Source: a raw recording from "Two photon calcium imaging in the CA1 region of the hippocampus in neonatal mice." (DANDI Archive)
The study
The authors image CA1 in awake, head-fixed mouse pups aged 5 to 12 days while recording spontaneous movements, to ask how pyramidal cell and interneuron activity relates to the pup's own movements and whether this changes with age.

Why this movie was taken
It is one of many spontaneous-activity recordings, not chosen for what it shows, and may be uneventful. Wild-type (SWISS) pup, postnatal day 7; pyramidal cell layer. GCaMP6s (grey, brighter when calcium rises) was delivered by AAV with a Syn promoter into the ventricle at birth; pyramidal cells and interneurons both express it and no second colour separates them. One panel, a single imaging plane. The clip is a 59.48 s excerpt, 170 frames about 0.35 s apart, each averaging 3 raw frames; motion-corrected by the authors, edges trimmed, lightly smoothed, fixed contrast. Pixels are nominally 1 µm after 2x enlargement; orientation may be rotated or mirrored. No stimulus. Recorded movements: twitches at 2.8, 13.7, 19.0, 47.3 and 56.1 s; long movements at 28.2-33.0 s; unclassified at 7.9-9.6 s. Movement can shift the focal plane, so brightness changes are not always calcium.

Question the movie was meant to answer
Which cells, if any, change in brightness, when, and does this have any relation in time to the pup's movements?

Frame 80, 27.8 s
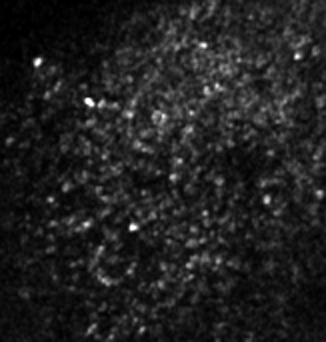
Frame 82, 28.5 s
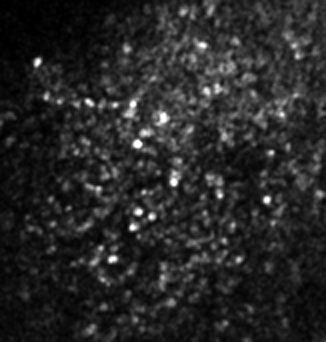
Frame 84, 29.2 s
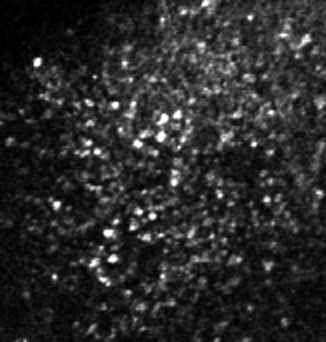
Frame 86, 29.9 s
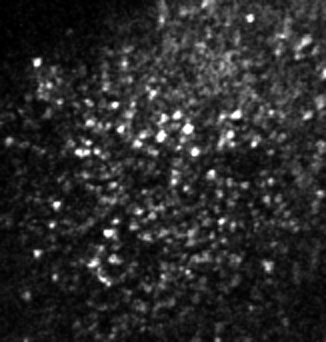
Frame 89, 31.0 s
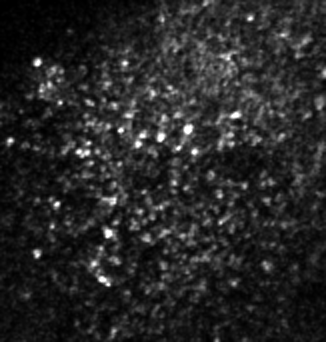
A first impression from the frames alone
A margin neuron separates the two large bursts: it joins the one that accompanies movement and fades through the one without. Seen: this cell climbs from 27.1 s, before the logged long movement, and is among the brightest cells from 27.8 to 30 s. In the second large burst (41.9-46 s, no logged movement) it is only moderate at 42.2-42.6 s and dims to a faint spot with a fine process by 45-46 s, while mid-layer cells are at their strongest. The notes report that it rises after all five twitches. Established: immature CA1 receives both movement-related feedback and internally generated drive. Inference: the cell may follow movement or its motor command rather than network burst size, so two similar-looking bursts could have different sources. Its early rise at 27.1 s would then point to pre-movement input or to small unlogged movement. Refocusing at twitches and a slow focal drift near 45 s are rival explanations.

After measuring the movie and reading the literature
Edge cell follows twitches and some movement-free bursts
One bright hippocampal cell in a week-old mouse pup brightened at all nine logged movements in two one-minute clips but also clearly in four of ten network events without logged movement, so it does not cleanly tell the two kinds apart.

What could not be tested comes first: no full session, motion energy, axial reference or cell label was available, and the second clip shows only the edge of the cell. Everything below concerns one cell in one pup.

At postnatal day 7 CA1 is largely driven from the body, and a twitch is usually followed by activity. The first reader proposed that a bright cell at the layer's edge separates a burst with movement from one without.

The recording partly bears this out. The cell rises from 26.8-27.1 s, about a second before the logged movement, and is the brightest of 470 candidate cells in the first burst. It rises after 5 of 5 twitches (p=0.0025), as only 3 of 470 do. In the second burst it brightens modestly at onset, 190 to 295 units, and then fades while others peak. Over this clip it rises at 7 of 7 movements and, above three times noise, at 0 of 4 movement-free events. This speaks for the reader.

Three findings narrow the claim. First, the bursts differ almost threefold in active area and share 38 cells of 176 and 109; 105 of the 176 first-burst cells fall off at least as much. Second, the fading is not visibly a focus effect: there is no displacement dip or drift then, and the 'process' region brightens by itself. Third, another clip of the same pup shows the same field shifted by about 39 pixels. There the cell's edge rises in 4 of 6 movement-free events, twice more than at either logged twitch: +164 and +112 against +98 and +38. Strip width and small residual shifts do not change this, and control strips follow the population far less (0.50 at most against 0.86). This meets the reader's refuting condition in two events of similar size, although a third gave only +44.

Pooled, the cell rises at 9 of 9 movements and 4 of 10 movement-free events. It does not separate the two kinds of event, but a bias remains possible (about 30%); its twitch responses exceed what field activity predicts and its second-burst response falls short. I favour, at about 55%, a highly responsive cell that joins many network events. What drives it is untested. The early rise is one event, closely followed by the population, and is most simply burst onset.

Averaging three frames cannot create these seconds-long changes; the one-minute excerpt, with four movement-free events, can exaggerate a separation.

The nearest opened paper is the source, PMC9363116, which reports movement-following activity at P7 and counts movement-associated cells. What is left is a single cell's event record, so interest is low.

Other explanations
1. Cell biased towards movement feedback or motor command (about 30%). For: 9 of 9 against 4 of 10 events, 5 of 5 twitches, p=0.0025, responses out of proportion to the population. Against: two movement-free rises in the second clip exceed both twitch rises there; a rise, though modest, in burst 2.
2. Refocusing makes the twitch 'responses' (about 8%). For: a brief dip marks each movement and the field signal rises afterwards. Against: rises last 1-2 s past the dip and decay over seconds; residual shift 0.2 px or less; only 3 of 470 ROIs follow all five twitches. No axial reference exists.
3. Focal drift causes the fading at 45 s (about 5%). For: the shape changes. Against: structure holds and the process region brightens about fourfold as the soma falls. A small local axial tilt cannot be excluded.
4. Early rise is pre-movement or corollary drive (under 10%, overlaps 1). For: 1.1-1.5 s lead, one event. Against: the population follows within about 0.4-0.7 s, so burst onset is simpler; the source says corollary discharge should act faster; logging error or an unlogged movement is possible.

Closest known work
Nearest: PMC9363116 (opened): same data set; activity follows movement at P7 and movement-associated cells are counted. Left as new: only one cell's event-by-event record in two clips, which is descriptive.
PMC10217913 (opened at passages): in neonatal rats somatosensory stimulation evokes early sharp waves like spontaneous ones in about 33% of trials. Same: movement-type input and spontaneous events share a form. Differs: LFP, anaesthetised rat, no cell imaging.
PMC6281370 (abstract only): twitch-onset corollary discharge in week-old rats, precerebellar nuclei, not CA1.
PMC7486410 (abstract only): early-born GABA hub cells in CA1; a possible type only, no evidence here.

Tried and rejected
Focal drift at 45 s: not seen by inactive-pixel correlation, shift or block correlation. Noise-texture index: did not single out burst 2, not used. Duplicate frames none; saturation 0.03% of pixels. Neuropil: ring 6-26 units vs 70-510 for the cell. Mirrored registrations 0.07-0.10 vs 0.75. Event finder of a check merged the 22.9 s event with the 19.0 s twitch; I count 22.9 s as movement-free using the direct window of a check. It also tagged the 46.8 s event of the second clip as movement; I use the direct windows of a check for both twitches (+98, +38, both above 2.8x noise, and +60 for the merged window).
Other-pup test used 4-5 twitches, often inside busy periods. P5 and P10 clips not opened.
PROCESSING: 3-frame averaging blurs onsets to about 0.35 s but cannot create or remove seconds-long rises. A single plane, so no projection. Excerpting matters most: one minute held only four movement-free events, and the separation is lost in the next excerpt. Fixed contrast saturates few pixels. Motion correction leaves axial shifts.

